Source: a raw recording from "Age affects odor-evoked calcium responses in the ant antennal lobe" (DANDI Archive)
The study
The authors image odour-evoked calcium signals in the antennal lobe of living clonal raider ant workers (Ooceraea biroi), asking whether odour coding differs between ants about two weeks old (nurse-like) and two months old (forager-like). Ants received five general odorants or two alarm pheromones, at 3% or 48% in paraffin oil, or the solvent.

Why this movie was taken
It is one recording of many, not chosen for what it shows, and may be uneventful. It shows the right antennal lobe of a young adult (20 days) given 48% ethanol, a general odorant, triggered from 2.4 to 7.4 s. GCaMP6s in Orco-positive olfactory sensory neurons reports calcium in their axons in the glomeruli. Two-photon; up is lateral, right is anterior. Top row: mean of 4 planes 25-70 µm deep; bottom: 4 planes 85-130 µm deep, with separate contrast. Left: fluorescence; right: change from the mean of the first 3 volumes (dark grey none, brighter a rise, darker a fall). 40 volumes, 1.21 s apart, 0 to 47.18 s; 0.385 µm per pixel. Only 8 of 33 planes are used, so some glomeruli are missed. Planes are aligned in x and y only; depth shifts can cause flicker or lobe-wide mottling, and bleaching slow dimming.

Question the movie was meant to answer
Does calcium in the glomeruli change around the ethanol stimulus, and if so where, when and for how long?

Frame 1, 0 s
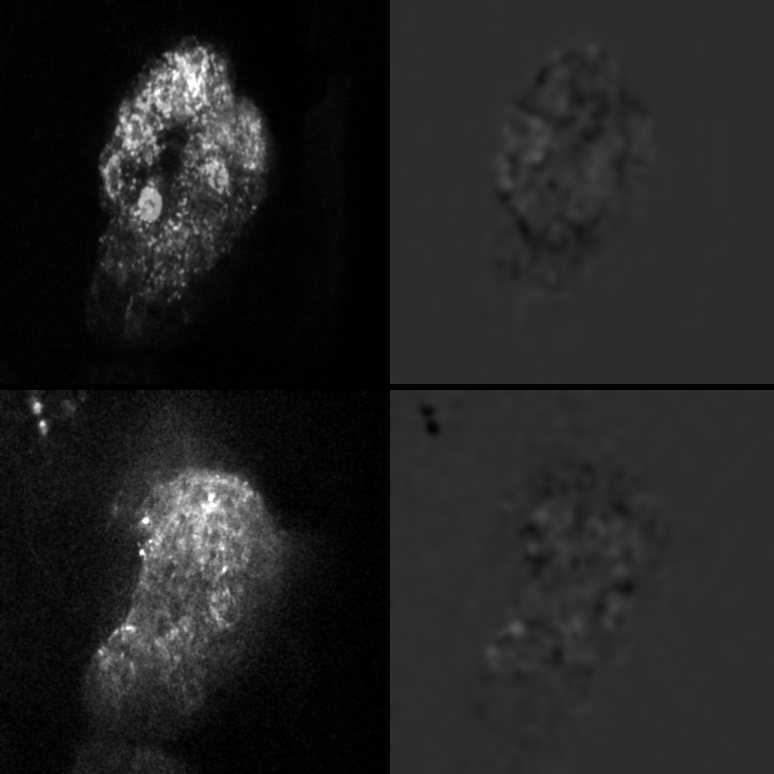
The ant's right antennal lobe is at rest, about two seconds before the ethanol trigger. Olfactory sensory neurons in the antenna send axons here, and in insects generally, axons from neurons with the same receptor converge on one or a few glomeruli, where they synapse onto projection neurons and local interneurons. Each odorant receptor works with the co-receptor Orco as a cation channel. Odour binding depolarises the neuron, spikes reach its terminals, and calcium enters to drive transmitter release. GCaMP6s reports that presynaptic calcium, so the signal is the lobe's input rather than its output.

In the shallow planes, labelled axons fill the neuropil with fine puncta, probably terminals and varicosities, and one compact oval glomerulus toward the posterior stands out. Its brightness could reflect denser labelled axons or higher resting calcium; one frame cannot separate these. The dim patches in the centre probably hold few labelled axons. Deeper, the axons form a more diffuse neuropil with faint glomerular outlines.

No glomerulus is clearly active: the change maps show only weak, mixed rises and falls, as expected from noise and small shifts, since this volume belongs to its own baseline. The test is whether ethanol recruits few glomeruli or many, and for how long.

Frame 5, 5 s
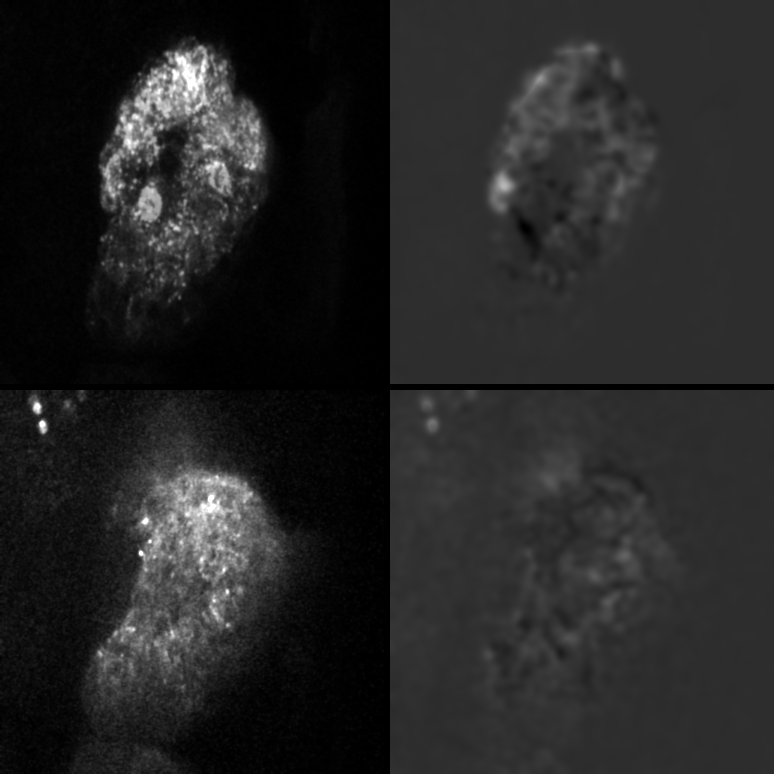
Ethanol has probably begun to drive several groups of olfactory sensory neurons. In this volume, about 2.4 s after the trigger, GCaMP6s jumps in axons at the posterior edge of the shallow lobe. Two glomeruli seem to be involved there: the dim interior of a bright-rimmed glomerulus brightens, and a small, faint ring just medial to it nearly doubles and stands out from dark neuropil. The bright oval glomerulus beside them shows no rise. The volume before, 1.2 s after the trigger, held only mottling, so the onset is quick. The delay probably combines odour travel to the antenna, receptor–Orco activation, and calcium and GCaMP6s build-up in the terminals, all blurred by 1.2 s sampling.

Sensory axons around the lateral and anterior margins brighten too, by 10-15% on average and by about 50% in a spot at the posterolateral edge. This looks like broader recruitment more than a depth shift, because the shallow anatomy still matches the pre-odour planes and a second ethanol trial in this ant gave a very similar map. The two deep ring-shaped glomeruli have gained only about 10%, too little to call yet. The fall beside the posterior focus recurs from before the trigger, so it is not evidence of inhibition.

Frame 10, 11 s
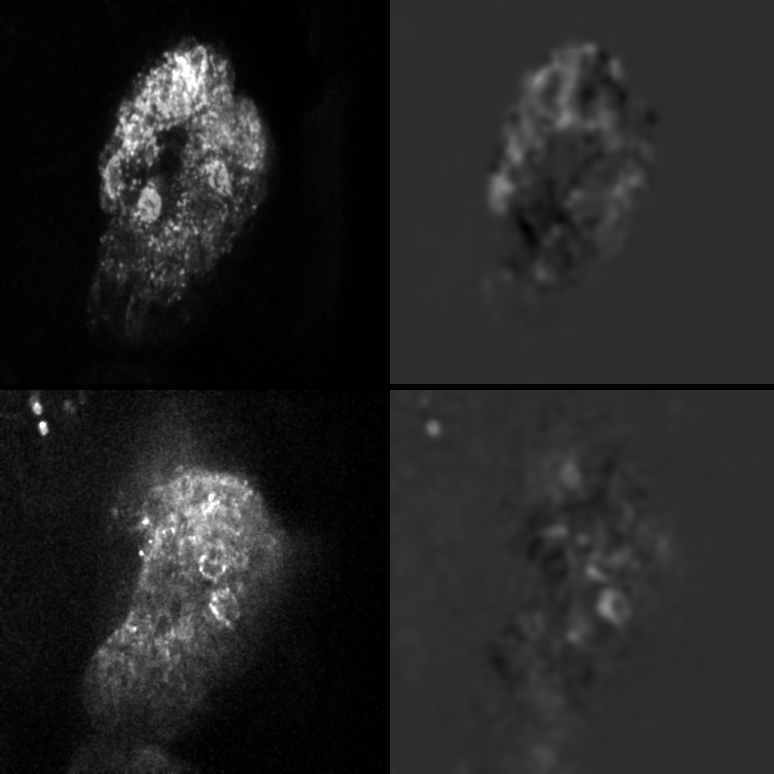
Ethanol's drive to the posterior olfactory sensory neurons peaks near 6 s and then wanes slowly. GCaMP6s in their axons eases slightly by 7 s, keeps falling after the trigger ends at 7.4 s, and at 11 s still holds about 60% of its peak rise. This persistence supports a real response. The tail could reflect lingering odour, continued receptor firing, or slow calcium clearance and indicator decay.

Axons along the lateral and anterior margins climb until 7-8 s, by about 20% on average, and the posterolateral edge rises almost as much as the posterior focus. A small medial patch rises from 6 s and largely fades. Their shared timing, with the shallow anatomy still matching baseline, favours genuine recruitment of other glomeruli.

In the deep lobe, two ring-shaped glomeruli brighten from 5 s to 25-30% above rest by 7-8 s, while the deep lobe as a whole gains under 10%. Both also brightened in a second ethanol trial in this ant, so a deep response is likely, although some depth shift may add to it. In honeybees, sensory axons end mainly in the glomerular rim, so the rings could be active terminals.

The bright oval glomerulus instead dips by 5-10% from about 8 s. In flies, local interneurons can inhibit sensory terminals (PMC4994068); movement of this small, bright structure could do the same.

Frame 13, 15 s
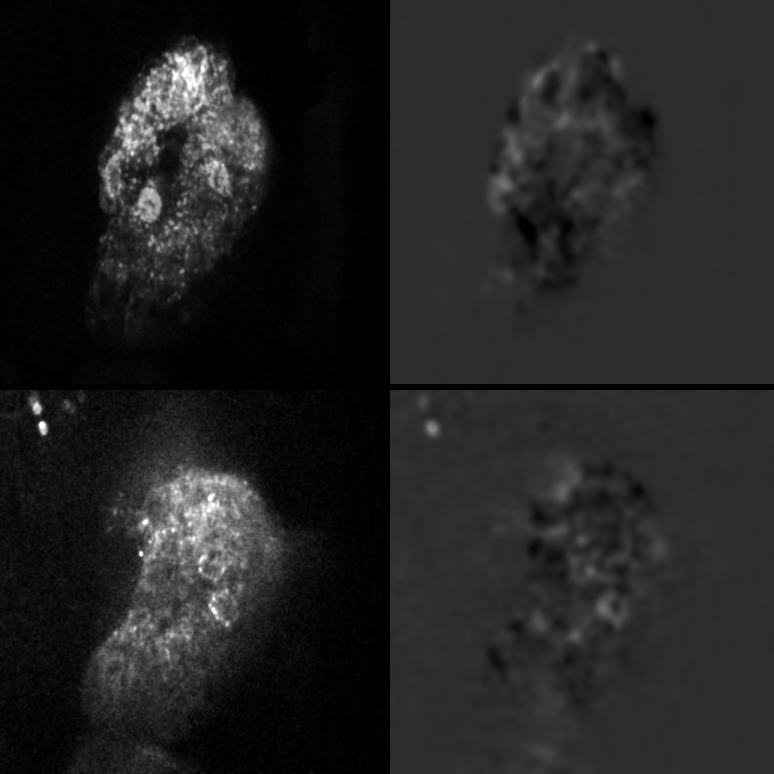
Calcium in the posterior olfactory sensory axons is sinking slowly back toward rest, with no second rise. GCaMP6s there dims in small steps, yet at 15 s, over 7 s after the trigger ended, it remains more than 20% above its starting level, around 40% of the peak rise. In mouse cortex GCaMP6s signals halve in under about 2 s (PMC4177405), so such a tail probably needs continued drive or slow calcium clearance. In flies, strong odour pulses leave sensory neurons firing for several seconds (PMC4994068). The tail was shorter in a second ethanol trial in this ant, so its length is not fixed, and displaced tissue may prolong it here.

Axons along the lateral and anterior margins lose most of their rise, except at the posterolateral edge, which stays nearly 30% up, and the small medial patch is gone by 13 s. Falls spread through the medial neuropil and anterior edge. Presynaptic inhibition by local interneurons, known in flies, could lower terminal calcium, but these falls are patchy and appear in both depths, which fits bleaching and movement better.

The two deep rings fade in step with the shallow axons, to about half their peak rise or less, as decaying calcium should. Bright spots outside the lobe still read as a rise, so depth may not be exactly at baseline.

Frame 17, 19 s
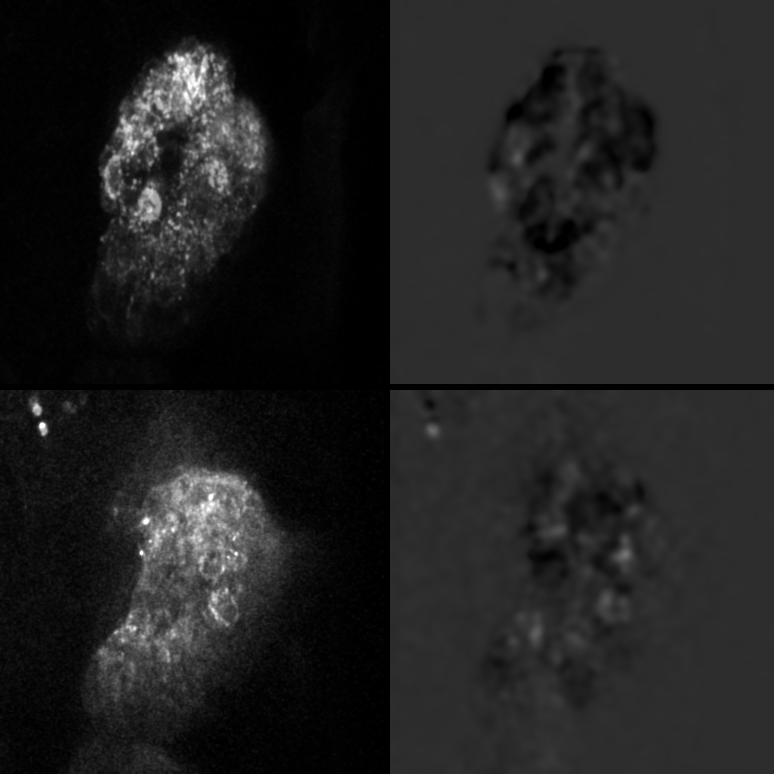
Calcium in the posterior olfactory sensory axons is approaching rest, about 12 s after the trigger ended. GCaMP6s there falls from roughly 25% above its starting level at 16 s to about 10% at 19 s, but the rest of the shallow lobe has slid to about 10% below, so these axons still stand out from their neighbours. The apparent brightening at 16 s belongs to a lobe-wide flicker: patches gain contrast while the posterior signal as a whole does not rise. A remnant this small no longer requires continued receptor drive, since tissue displacement could produce it.

The shallow axons slip below baseline gradually, on average from about 15 s, as the response decays and bleaching accumulates. Another ant whose lobe barely responded to ethanol dimmed as much by this time. A last drop of about 5% between 18 and 19 s is too abrupt for bleaching, and no stimulus accompanies it. It is strongest at the posterolateral edge and in a crescent medial to the oval glomerulus, whose outline shrinks briefly, so a small depth shift is likelier than lobe-wide inhibition. The deep rings keep only a trace of their rise or have lost it, and the small new rise beside them is weak evidence for a late response.

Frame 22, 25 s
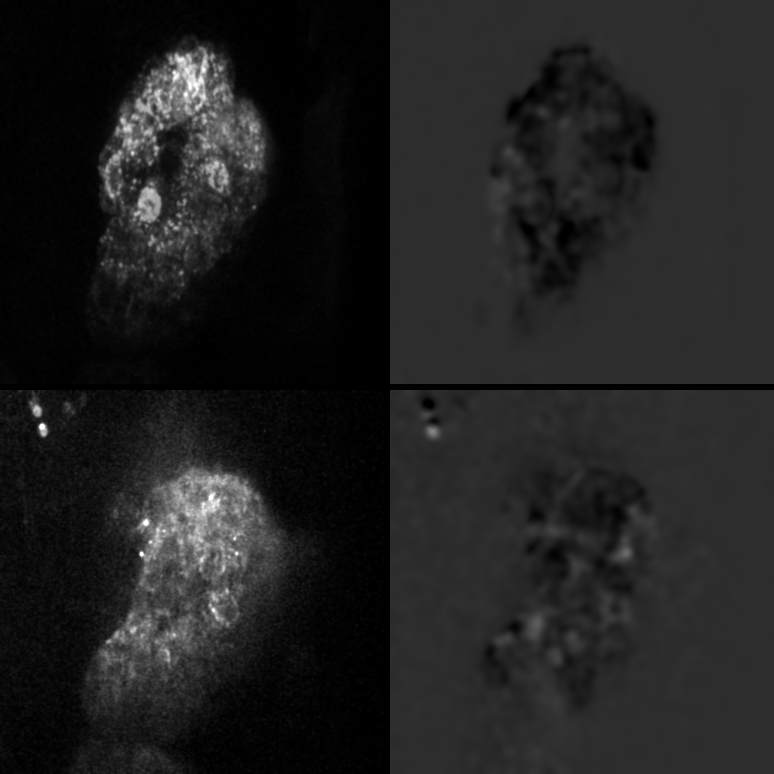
Olfactory sensory neurons show no new response in this interval. Between 19 and 25 s, GCaMP6s at the posterior edge stays roughly 10% above its starting level, while most of the shallow lobe sits about 10% below. This remnant changes shape from volume to volume rather than decaying smoothly, and a second ethanol trial in this ant left none, so displaced tissue explains it better than lingering receptor drive. A slow tail of the response cannot be excluded.

Axons across most of the shallow lobe hold near this reduced level, as expected once the response is over and bleaching has dimmed the indicator. The fall medial to the oval glomerulus splits into two patches by 22 s, rearranges at 23 s and splits again at 24 s. With no stimulus to drive it, interneuron inhibition would not be expected to switch on that timescale. Medial puncta also thin out as faint rounded outlines appear, and a deep glomerular ring blurs, so the planes are probably sampling slightly different axons. Weak inhibition cannot be excluded.

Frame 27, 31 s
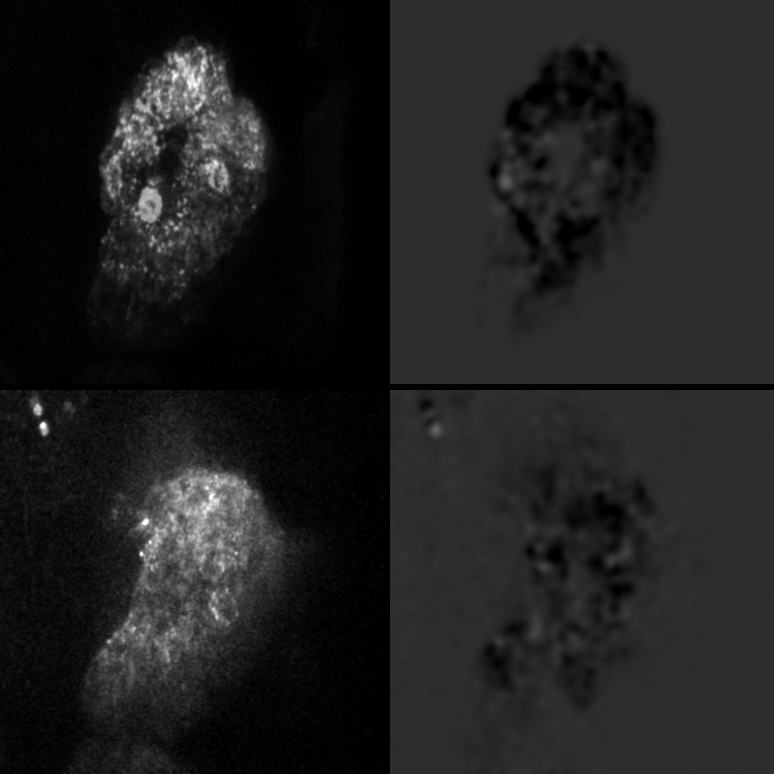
Olfactory sensory neurons still show no convincing new response, and their axons stay near or below baseline calcium more than 20 s after ethanol ended. GCaMP6s at the posterior margin brightens slightly at 28 s, in two small patches, then shrinks to a spot by 31 s. Without a new stimulus, and with dark falls right beside it, this looks more like displaced axons than renewed receptor drive, although spontaneous firing could contribute.

The fall medial to the oval glomerulus eases at 27-28 s and returns by 29-31 s, while axons in the lateral lobe darken most at 31 s. Bleaching cannot reverse, so it does not explain the medial change. The bright spots outside the lobe recover to around baseline at 28 s, which favours a brief return toward the original depth. They do not track the later lateral darkening, however. The medial fall returns to roughly the same place, which a recurring depth or local inhibition could both produce, but nothing here positively supports inhibition.

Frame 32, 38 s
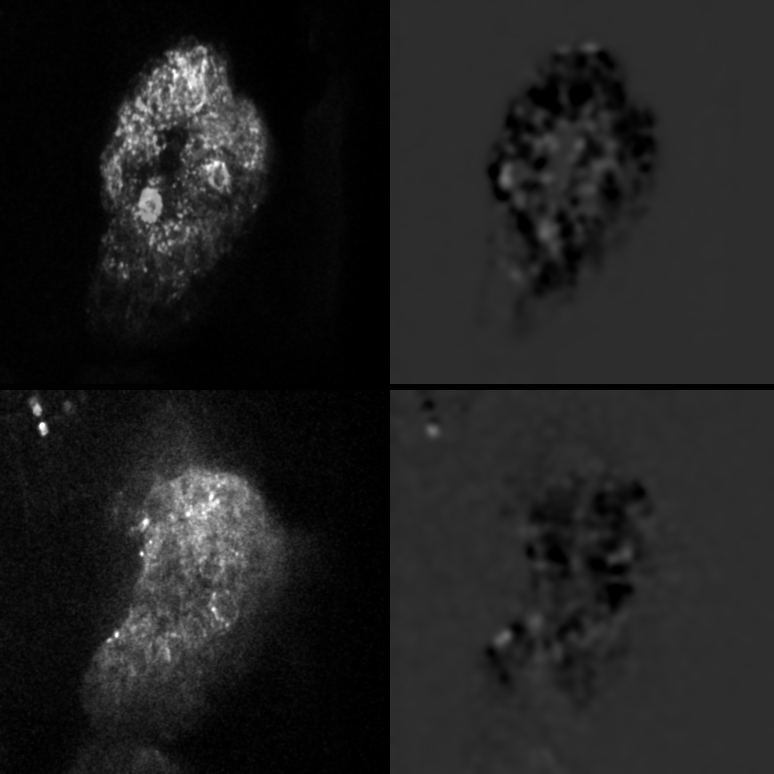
Olfactory sensory neurons show no convincing new response, 25-30 s after ethanol ended. Instead, between 31 and 33 s the change pattern rearranges across the shallow lobe in one step, then largely holds to 38 s. The broad fall medial to the oval glomerulus breaks up and a small rise appears within it, strongest around 36-38 s, while lateral and anterior axons stay below baseline. Spontaneous firing could raise calcium in a few terminals, but rises and falls now sit side by side throughout the lobe, as expected when fixed axons shift against their baseline image.

Anatomy supports this: curved rims become clearer among the lateral puncta, the anterior shallow glomerulus looks more hollow, and the deep ring loses part of its outline as bright puncta appear at the deep lobe's posterior edge. The planes have probably settled at a slightly different depth. The posterior spot persists with a fall beside it, so it is not evidence of lingering ethanol drive. Replacement of the medial fall also weakens the case for sustained interneuron inhibition there.

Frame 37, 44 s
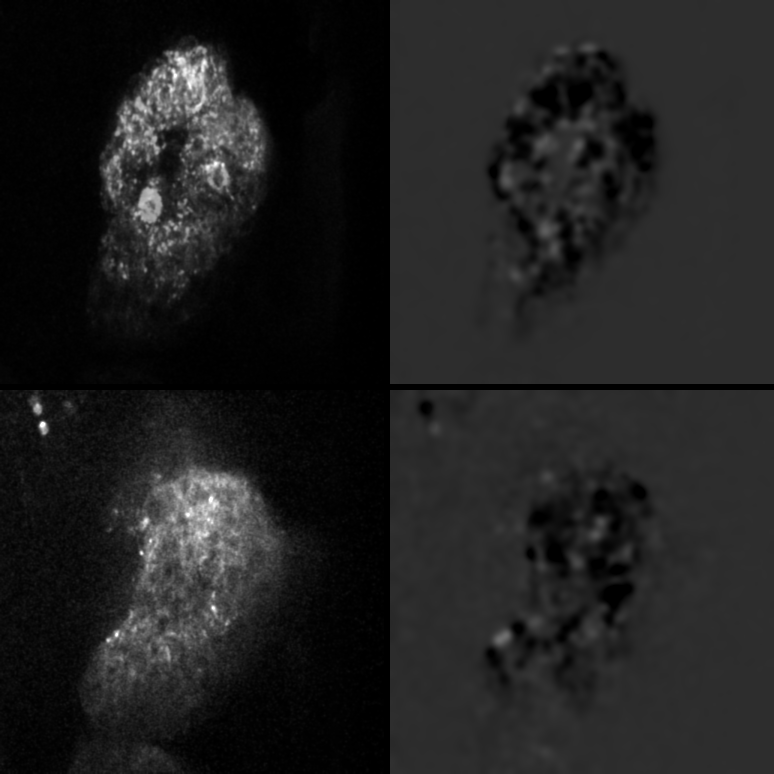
Olfactory sensory neurons stay quiet as far as GCaMP6s can show, more than 30 s after ethanol ended, with no glomerulus starting a sustained calcium rise. The patchwork in the shallow axons largely persists, except that rises and falls both fade at 41 s, become strongest at 42 s and ease again by 44 s. The posterior spot and the rise medial to the oval glomerulus follow this flicker together. Renewed receptor drive or interneuron inhibition would not be expected to scale opposite changes together so briefly, whereas axons moving relative to their baseline depth would.

In the deep lobe, the anterior ring-shaped glomerulus loses most of its remaining outline, and the fall over its lateral side grows. Its terminals could be losing calcium, but the bright spots outside the lobe also shift toward a fall, so changing depth is likelier. The flicker means the depth had not fully settled, as I suggested at 38 s.

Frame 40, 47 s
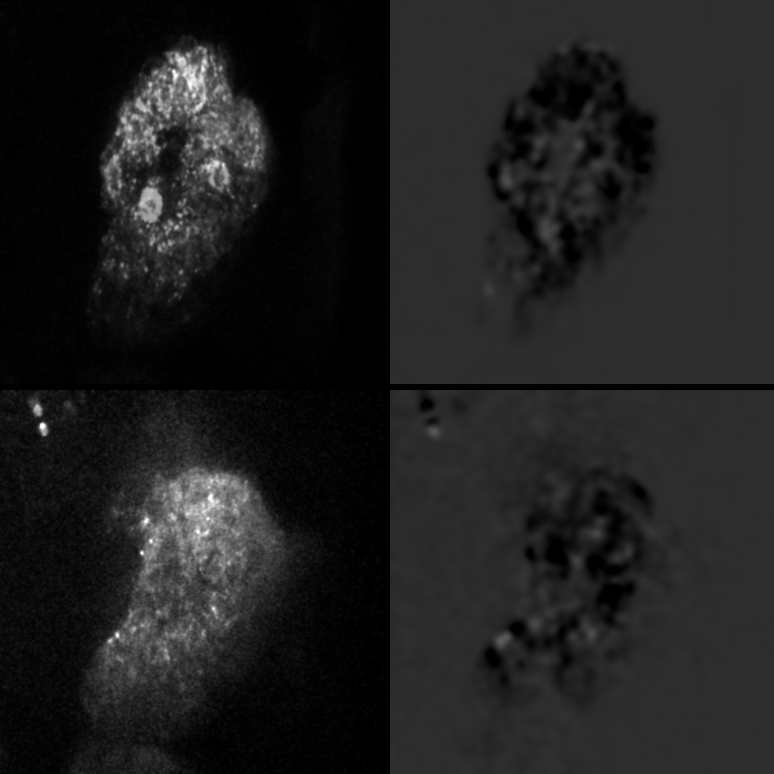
Olfactory sensory neurons end the recording without a new glomerular response, about 40 s after ethanol ended. The rises at the posterior spot and medial to the oval glomerulus weaken at 45 s, return together at 46 s, and fade again by 47 s as falls spread over the shallow lobe. The posterior spot nearly vanishes at 45 s and leaves only a faint trace farther back at 47 s. Odour-driven terminals should not blink in step with their surroundings, and the bright spots outside the lobe also change, so axons moving in depth explain this better, with bleaching adding to the lasting dimming.

Overall, ethanol's best-supported effect is a calcium rise in two neighbouring glomeruli at the posterior edge of the shallow lobe, starting by about 5 s, peaking near 6 s, halving by about 13 s and fading to a small remnant by 19 s. Weaker recruitment along the lateral and anterior margins and in two deep ring-shaped glomeruli is likely, because a second ethanol trial in this ant repeated it. Later inhibition remains unproven. Without the solvent trial, the response still cannot be assigned to ethanol rather than airflow or solvent.

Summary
Olfactory sensory neurons carry odour information from the antenna to the lobe's glomeruli, where presynaptic calcium drives transmitter release. GCaMP6s reports this calcium, so the movie shows the lobe's input, not its output. At 0 s no glomerulus was clearly active. By 5 s, about 2.4 s after the trigger, axons raised their calcium at the posterior edge of the shallow lobe, in a bright-rimmed glomerulus and a small, faint ring beside it. The posterior rise peaked near 6 s at about 65%, had halved by 13 s and was down to about 10% at 19 s. Lateral and anterior axons rose about 20% on average, with a posterolateral spot almost as strong as the posterior focus, and most lost this by about 15 s. Two deep ring-shaped glomeruli rose 25-30% by 7-8 s. A second ethanol trial in this ant repeated this layout, so much of it is probably real recruitment. From about 15 s shallow axons slid below baseline, with a small step at 18-19 s, then the pattern rearranged at 31-33 s and flickered until 47 s. Bleaching and tissue movement explain these late changes better than inhibition or renewed receptor drive.

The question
Yes, although not a complete map. Calcium rises around the stimulus most clearly in two neighbouring glomeruli at the posterior edge of the shallow lobe, from about 5 s, peaking near 6 s and largely fading by 15-19 s. Weaker rises with the same onset are likely along the lateral and anterior margins and in two deep ring-shaped glomeruli, since they recur in a second trial. The 0 and 11 s frames shown here support it: no clear focus before the trigger, a distinct one afterwards. The 25, 38 and 47 s frames show mostly falls and mixed patches, with no convincing late response. Other ants given ethanol differed: one responded in a few lateral glomeruli, another barely at all. Depth shifts, skipped planes and the missing solvent trial prevent firm attribution to ethanol.

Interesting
1. The oval glomerulus is the most evenly bright in the shallow planes, yet it does not rise and instead dips 5-10% after the odour. It also failed to rise when the same ant smelled isopropanol, which drove most of the lobe strongly. Its neurons may be tuned to other odours, be inhibited by interneurons, or carry a near-saturated indicator; movement could cause the small dip. The lack of a rise is certain, the cause unknown. A calcium-independent co-label and a wider odour panel would help separate these.

2. Posterior axons stayed raised for over 7 s after the trigger, longer than GCaMP6s decay usually needs, but the tail was shorter in a second trial. Lingering ethanol or sustained sensory firing, as strong odour pulses cause in flies (PMC4994068), could prolong it. I am moderately confident in the tail, less in its cause. Measuring odour at the antenna, recording antennal spikes and varying pulse length with full-depth imaging would test this.

3. Some glomeruli appear as bright rims around dimmer cores, such as the deep rings at 11 s and the anterior shallow glomerulus at 38 s. Sensory terminals may concentrate in the rim, as in honeybees, yet the interior of the rimmed posterior glomerulus also brightened during ethanol, so some active axons may reach the core. I am fairly confident in the rims, less in the wiring, since appearance varies with depth. Fixed-tissue stacks with synaptic and projection-neuron labels would test it.

